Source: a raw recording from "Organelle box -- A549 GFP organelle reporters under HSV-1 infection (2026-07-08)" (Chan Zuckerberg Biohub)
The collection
Live A549 human lung adenocarcinoma cells, each well carrying one GFP-tagged organelle marker, were filmed uninfected or with mCherry-tagged herpes simplex virus 1 (HSV-1) at MOI 3. For this marker there are 18 uninfected fields (wells A2, D2) and 32 infected fields (wells B2, C2).

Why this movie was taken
It is one field of the uninfected control, well A2, and was not chosen for what it shows. Four panels show the same field. Top left: GFP-tagged TOMM20, a mitochondrial outer membrane marker, as a maximum projection that may not span the cells' whole depth. Top right: label-free phase, one plane. Bottom left: the virus's mCherry channel, one plane; no virus was added to this well. Bottom right: Hoechst (DNA), one plane. Spinning-disk confocal; 7 frames, at 0, 3, 6, 9, 12, 15 and 18 h after virus was added to the infected wells; 0.351 µm per pixel. Cells can move, divide or detach unseen between frames. Fluorescence is shown with gamma 0.7 and fixed contrast, and the brightest parts can saturate. Bleaching, drift and focus are not corrected. Fields of one well may overlap and are not independent replicates.

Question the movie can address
What do the mitochondrial marker, cell outlines and nuclei of uninfected cells do over 18 h, as a baseline for the infected wells?

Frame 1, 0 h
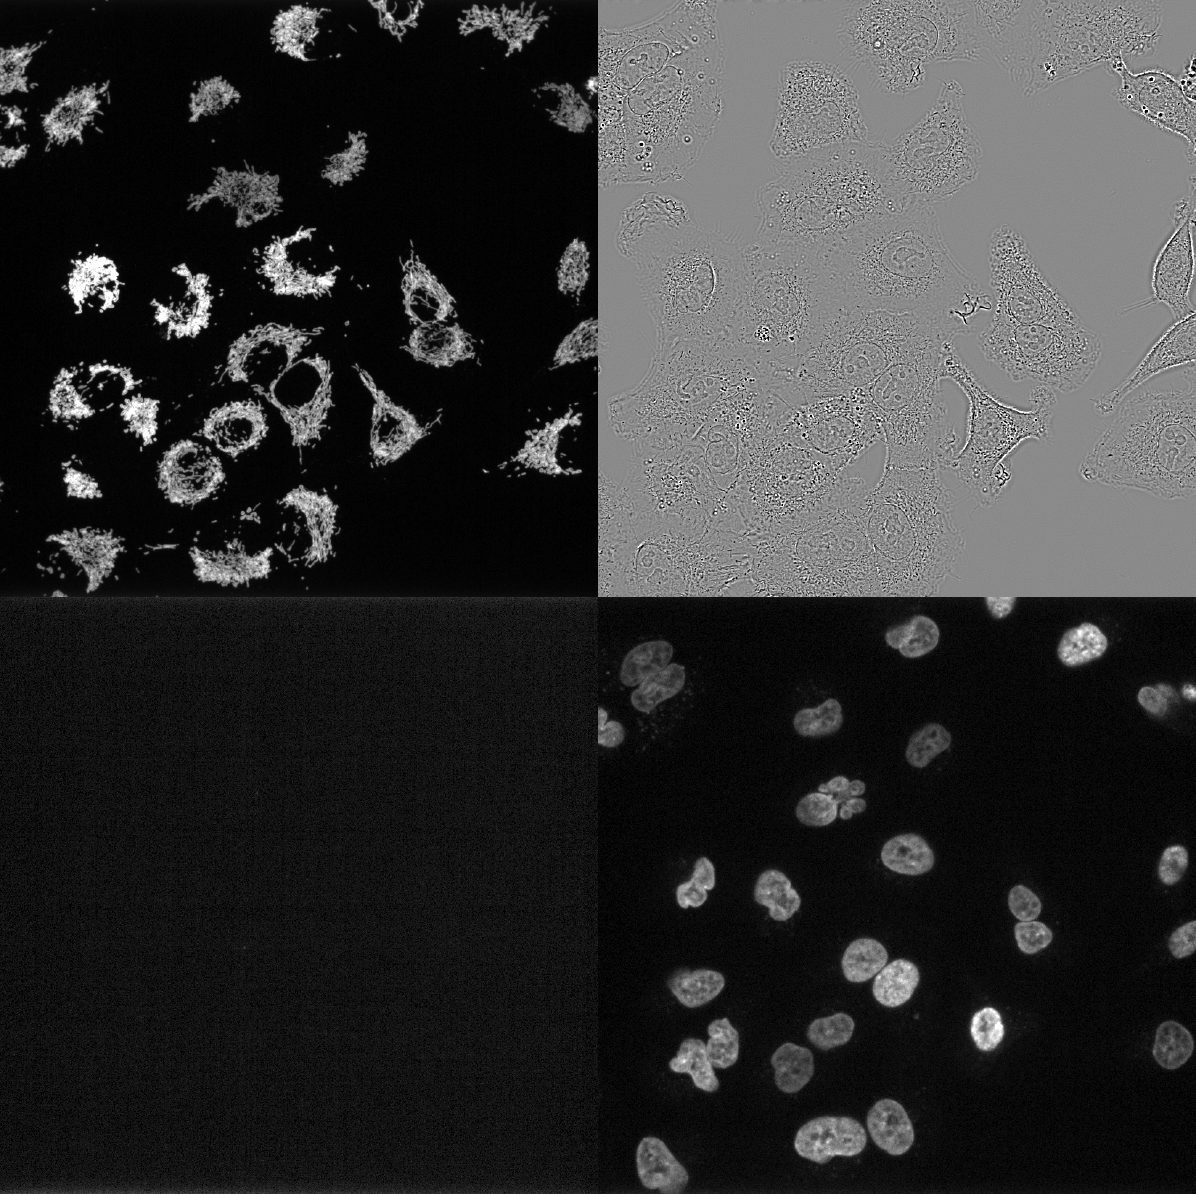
These A549 lung carcinoma cells carry GFP on TOMM20, a receptor of the outer-membrane complex that admits nuclear-encoded proteins into mitochondria, so the signal outlines the organelles but does not report respiration or membrane potential. In mammalian cells generally, mitochondria fuse through mitofusins and OPA1, divide through DRP1 and travel on microtubules; that balance sets whether they look like long tubules or short fragments. HSV-1 is known to disturb mitochondrial shape and position, so this well asks how much change occurs without virus; its mCherry channel shows no cell-associated signal.

At the start, the cells are mostly flat and spread, in a loose patch with open substrate beside it, and no nucleus shows clear mitotic chromosomes. Mitochondria gather around the nucleus, as a full ring in some cells and a one-sided crescent in others, leaving the outer cytoplasm sparse. Cells differ before any time has passed: those near the centre hold long, separate tubules, while several to their left have brighter, shorter, clumped mitochondria, perhaps from higher reporter expression or stress, although saturation can merge neighbours. Several nuclei are lobed, and one cell has a cluster of small extra nuclei, probably from an earlier faulty division. Fragmentation and misshapen nuclei therefore cannot by themselves signal infection.

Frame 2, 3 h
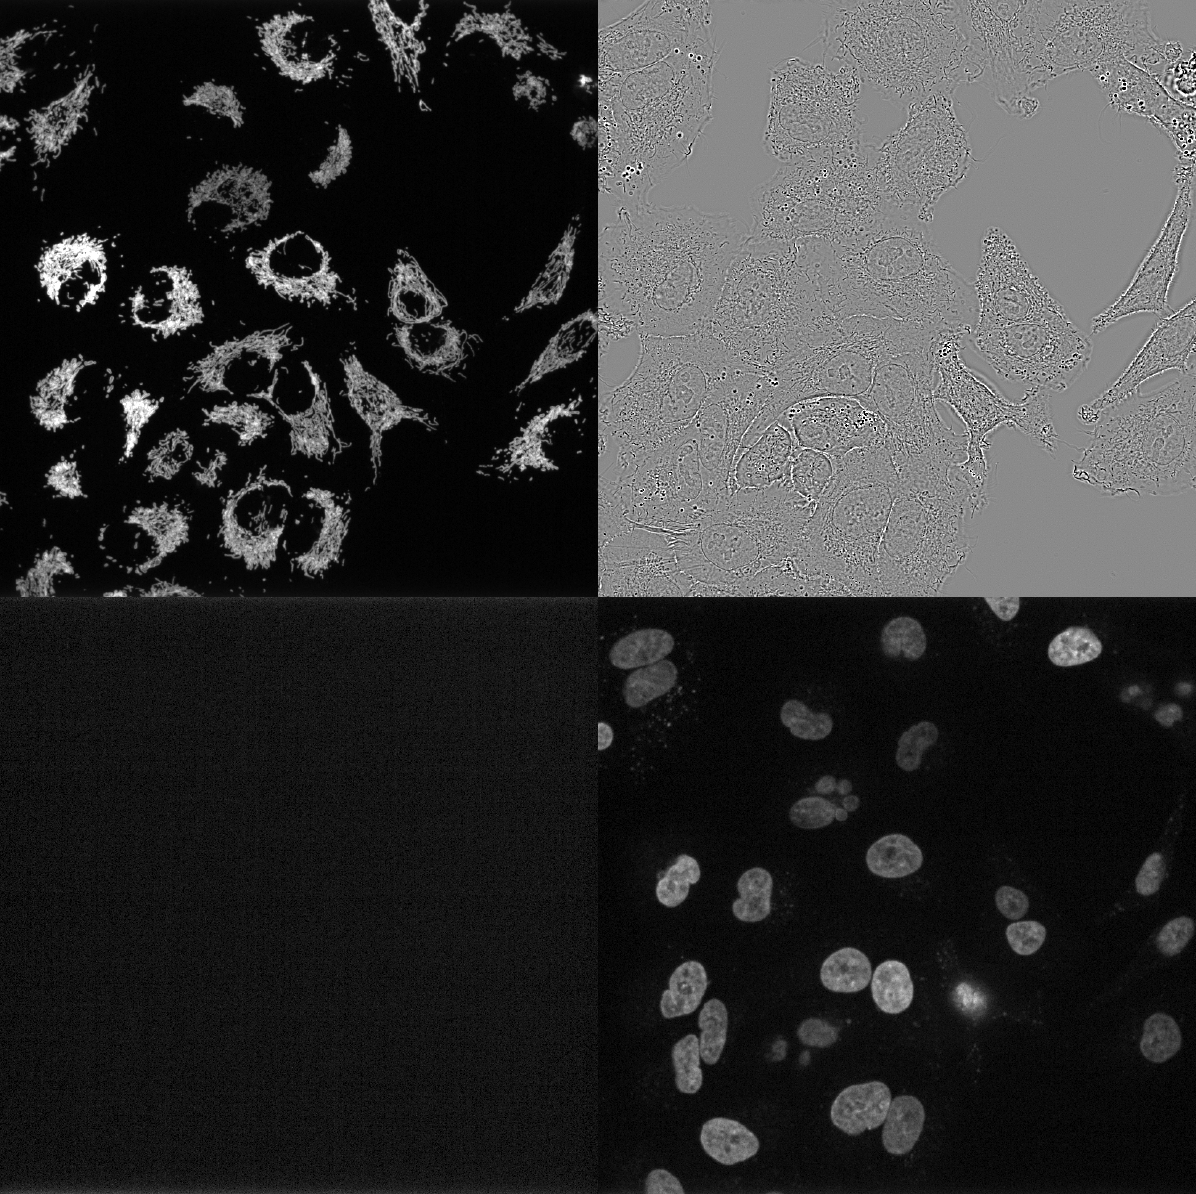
The cells have kept moving and spreading, and their mitochondria follow the new shapes. At the left of the patch, the bright clumps seen at 0 h have opened into more separate short tubules, and the brightest cell's mitochondria cover about half as much area again while staying bright. The clumping was thus partly reversible, which fits cells flattening after handling, though focus or projected depth could contribute. Nearby lobed nuclei also look smoother. At the patch's right edge, a spindle-shaped cell has lengthened and its mitochondria lie along its axis, probably on microtubule tracks.

Below the central pair, two small, raised cells lie where one ring of mitochondria surrounded one nucleus, probably a division completed between frames, though no mitotic stage was caught. Their nuclei look small and dim and their mitochondria unequal, but one Hoechst plane may cut only the caps of raised nuclei, and stacked mitochondria overlap in projection, so neither nuclear size nor mitochondrial share can be judged. The branched cell to their right is also raised and has a hazy nucleus, probably lying out of plane, since its tubules are intact.

At the field's right edge, a rounded, granular body with compact TOMM20 signal and a small Hoechst spot is probably a dying cell or its remains; both signals have fallen since 0 h. The cell with extra small nuclei persists, and mCherry remains absent.

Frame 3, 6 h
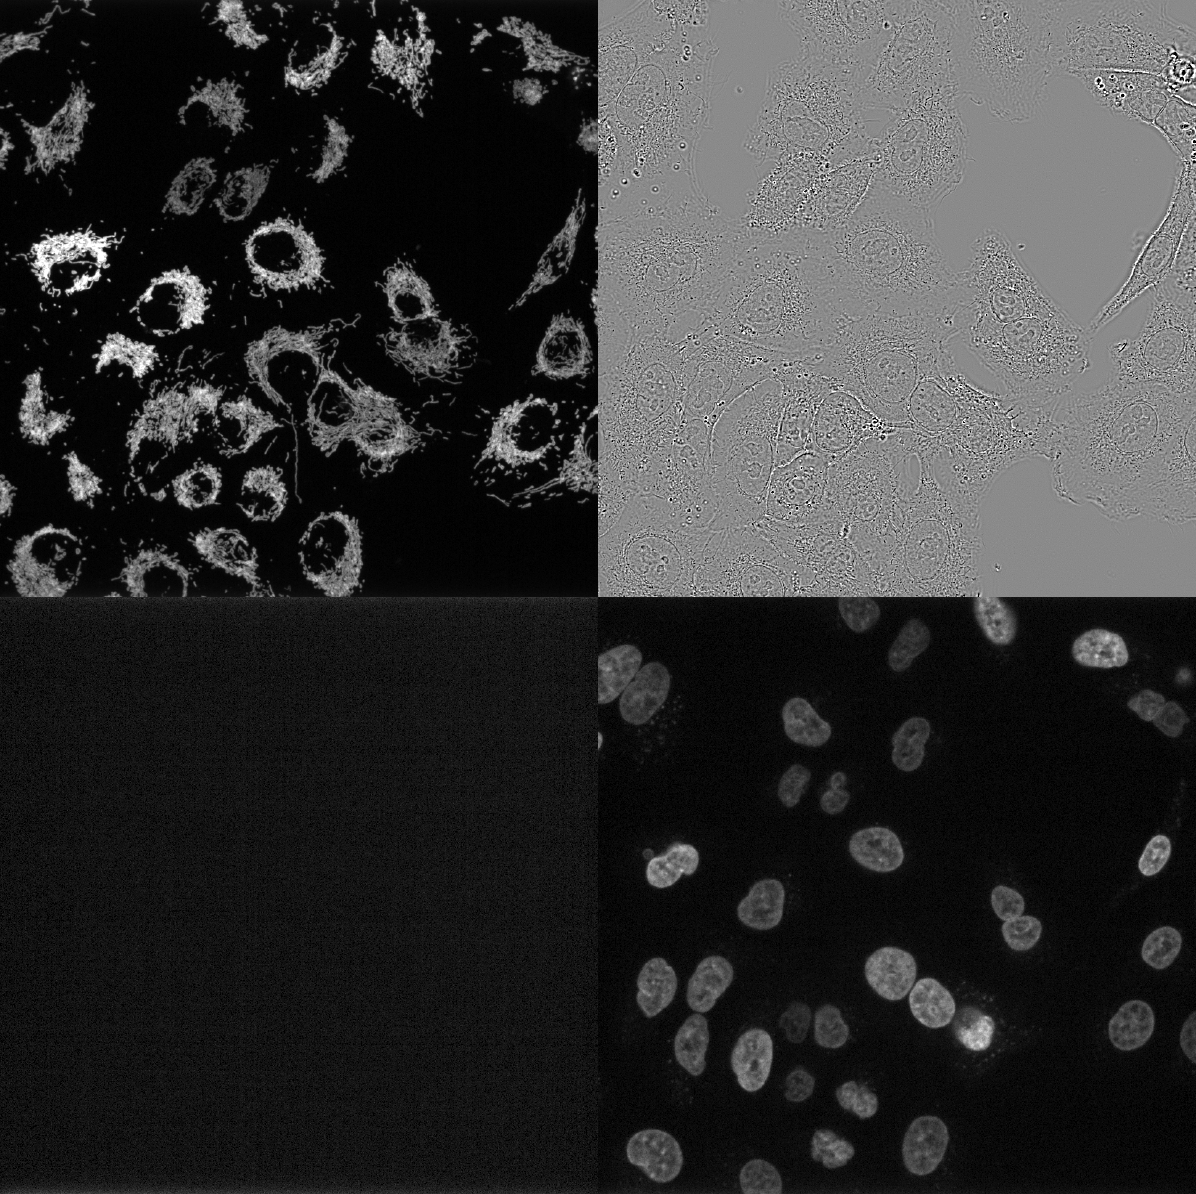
The culture is still proliferating. The cell that carried the cluster of extra small nuclei has been replaced by two adjoining cells with the same dim TOMM20 signal, one with an oval nucleus and the other with a budded one. It probably divided unseen: nuclear envelope breakdown would have let most of the scattered DNA rejoin the daughter nuclei, though imperfectly. Near the bottom, two lobed nuclei, each with its own mitochondria, lie where one large nucleus was, probably another recent division. Of the two small cells seen at 3 h, one now probably has a fuller mitochondrial ring around a rounder nucleus, consistent with a daughter flattening in early G1; its sister is harder to follow among crowded neighbours.

Mitochondria continue to follow cell shape. An elongated cell at the right edge has broadened, and its axially aligned mitochondria now ring the nucleus. A long, thin tubule extends from the central pair, perhaps drawn out along a microtubule. The branched cell has spread against this pair with its tubules intact; its nucleus is part sharp and part haze, as a nucleus tilted through the focal plane would be, so death is unlikely. The probable dying cell at the right edge keeps only a few TOMM20 spots. mCherry stays absent.

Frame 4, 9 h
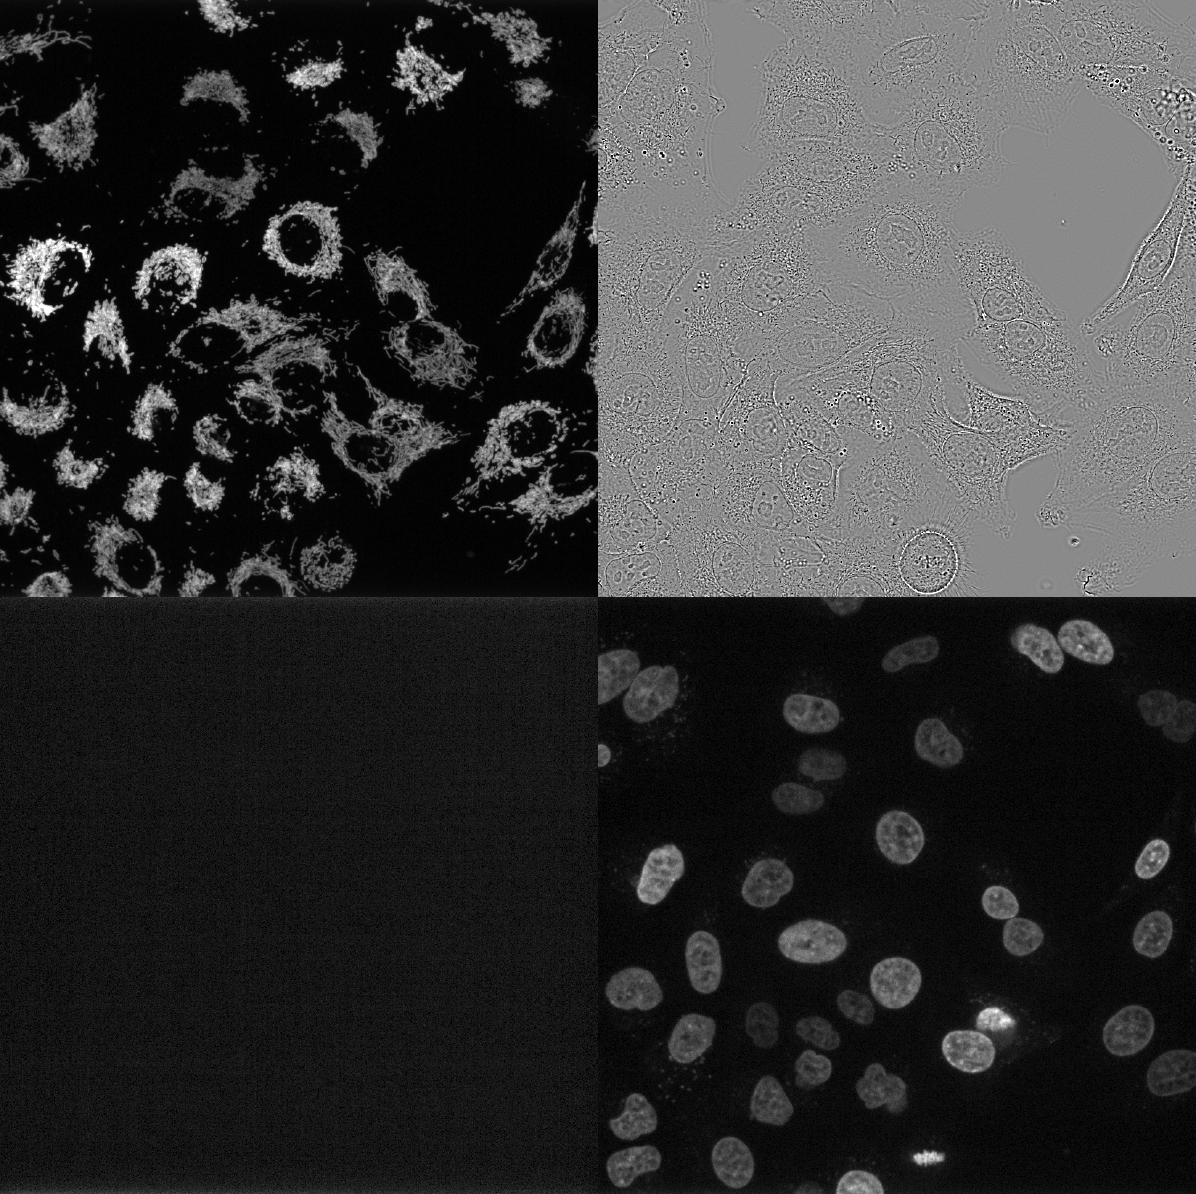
The culture is still cycling, and this frame catches its first clear mitosis. Near the bottom, a cell whose mitochondria partly ringed a round interphase nucleus at 6 h has rounded up, leaving thin retraction fibres on the substrate, and its chromosomes form a compact bar, a metaphase plate seen edge-on. Its mitochondria are now short pieces scattered through the cytoplasm. In other mammalian cells, CDK1 activates DRP1 at mitotic entry, and fission peaking by metaphase helps both daughters inherit mitochondria (PMC10378656); that probably applies here, and it makes fragmentation part of the uninfected baseline.

The dim presumed daughters have flattened together, with mitochondria mostly between their nuclei, and the budded nucleus now looks oval. Another nucleus near the bottom stays strongly lobed.

Beside the central cells, the branched cell stands raised against a flatter neighbour with a smooth interphase nucleus. One side of the branched cell's nucleus is bright and the rest is haze, inside a complete ring of long tubules, so a tilted nucleus partly out of plane explains it better than condensation or death.

At the right edge, the probable dying cell has lost nearly all its TOMM20 signal while its granular remains persist. mCherry stays absent.

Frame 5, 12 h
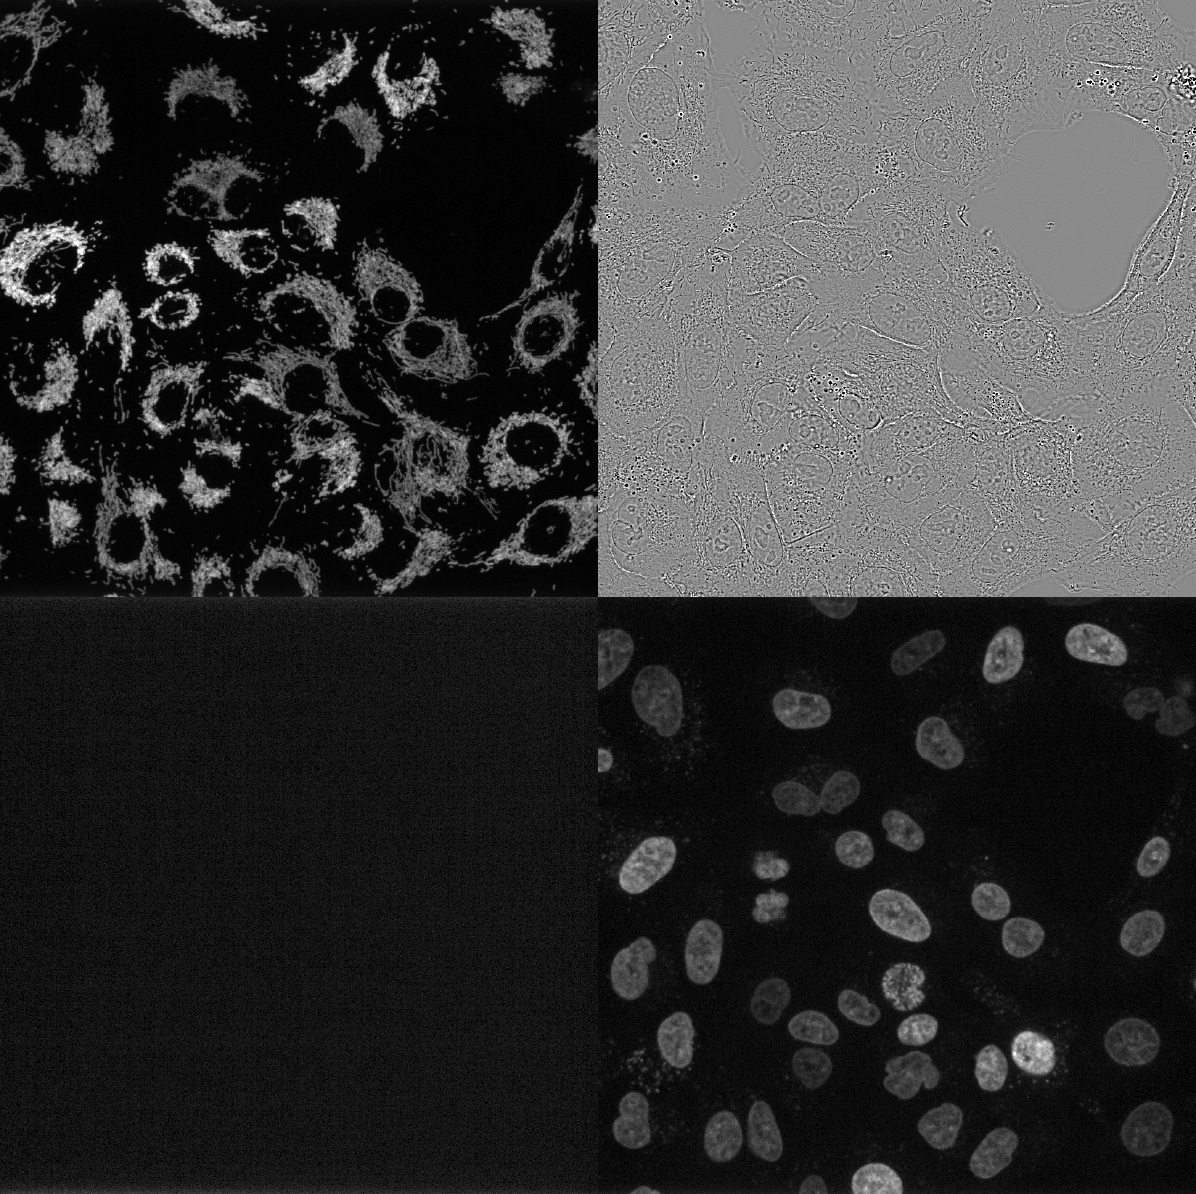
The culture is still dividing, with at least three divisions completed in this interval. The metaphase cell near the bottom has been replaced by two spread cells with interphase nuclei, each with its own one-sided cluster of mitochondria, so its scattered organelles reached both daughters and regathered. Above and left of the central pair, two cells that each had one nucleus at 9 h have probably given rise to two pairs. One pair has small, bright, lobed nuclei inside small rings of short mitochondria, as expected soon after mitotic exit.

The lower central cell's chromatin is now granular and condensed, consistent with prophase, yet its mitochondria remain long. In this cell, fragmentation must therefore come later than early condensation. Elsewhere it has been placed in prophase or already in G2 (PMC3542011), so the timing probably varies between cells.

Beside it, three intact nuclei lie where the branched cell's nucleus and its neighbour were, among long tubules. The brightest is large and smooth, probably the branched cell's nucleus lying flat and in focus again. The two smaller ones each carry a little under half the neighbour's earlier Hoechst signal, so the neighbour probably divided; a single plane makes this support, not proof.

Cells have also spread over much of the open substrate at lower right, leaving a smaller gap. mCherry stays absent.

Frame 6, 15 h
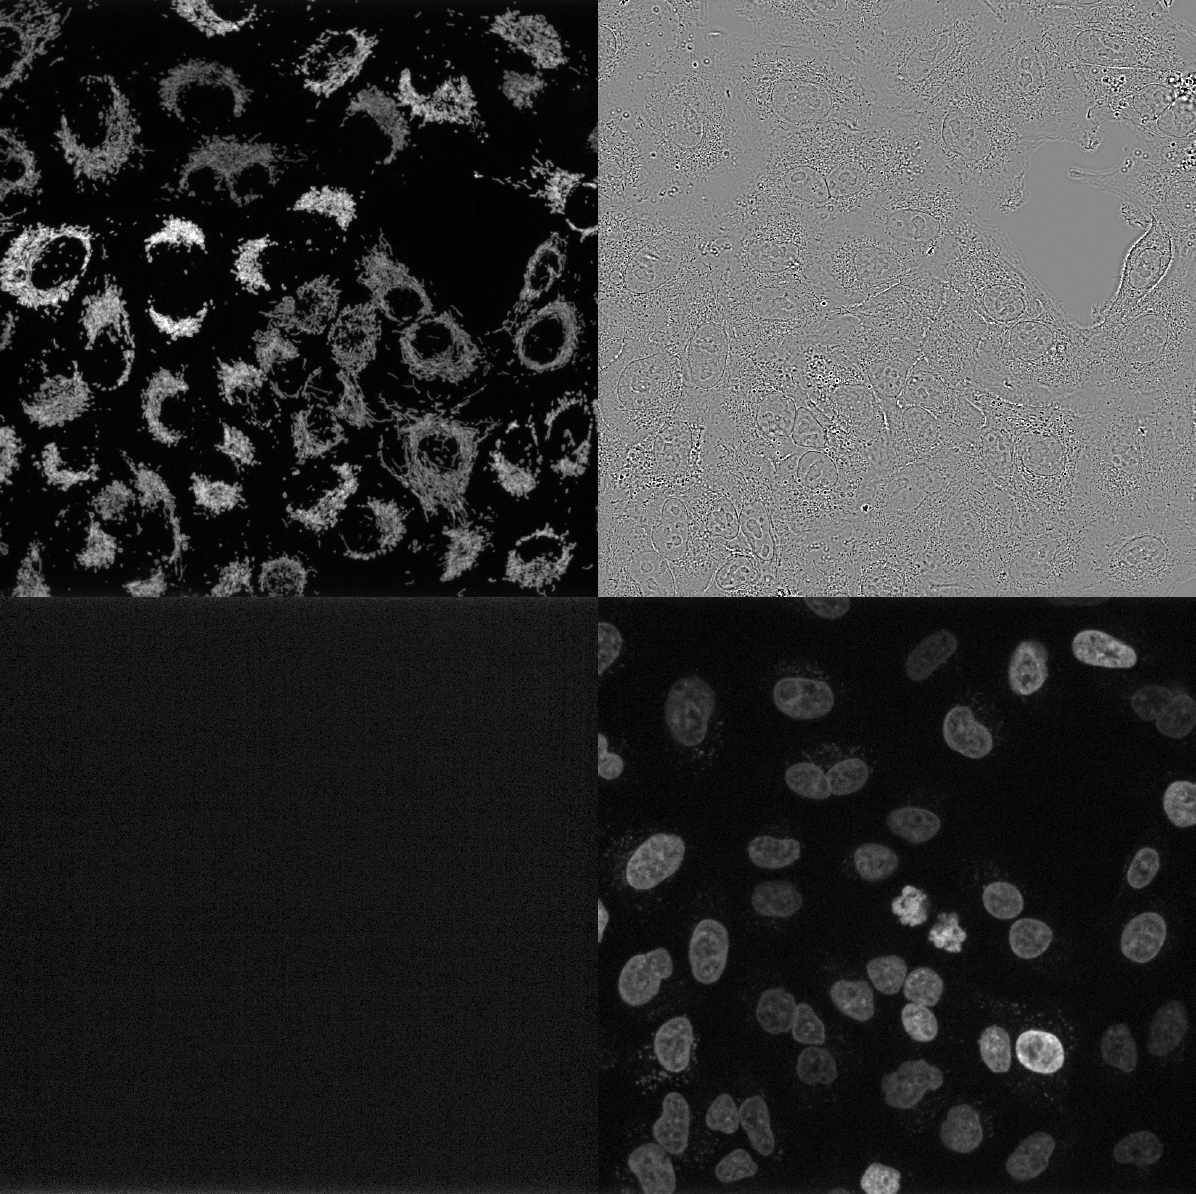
The culture keeps dividing, and one mother-to-daughter sequence supports the earlier prophase reading: the lower central cell's granular nucleus has been replaced by two smooth nuclei, with long tubules already present beside them. The upper central cell, still in interphase at 12 h, has also divided; its two small, bright, lobed nuclei suggest recent mitotic exit, while each daughter holds a compact patch of short-to-medium tubules. Toward the right edge, one nucleus ringed by mitochondria has become two, each with its own share, probably another division.

The lobed daughter nuclei seen at 12 h have become larger, smoother and dimmer, consistent with chromatin decondensing in G1. Their small mitochondrial rings have become bright crescents on opposite outer sides of the pair, perhaps following microtubule organising centres. Perinuclear clustering is therefore also part of the uninfected baseline.

A cell entering from the right extends a mitochondria-containing protrusion into the shrinking gap, while the neighbouring spindle-shaped cell has shortened. mCherry stays absent.

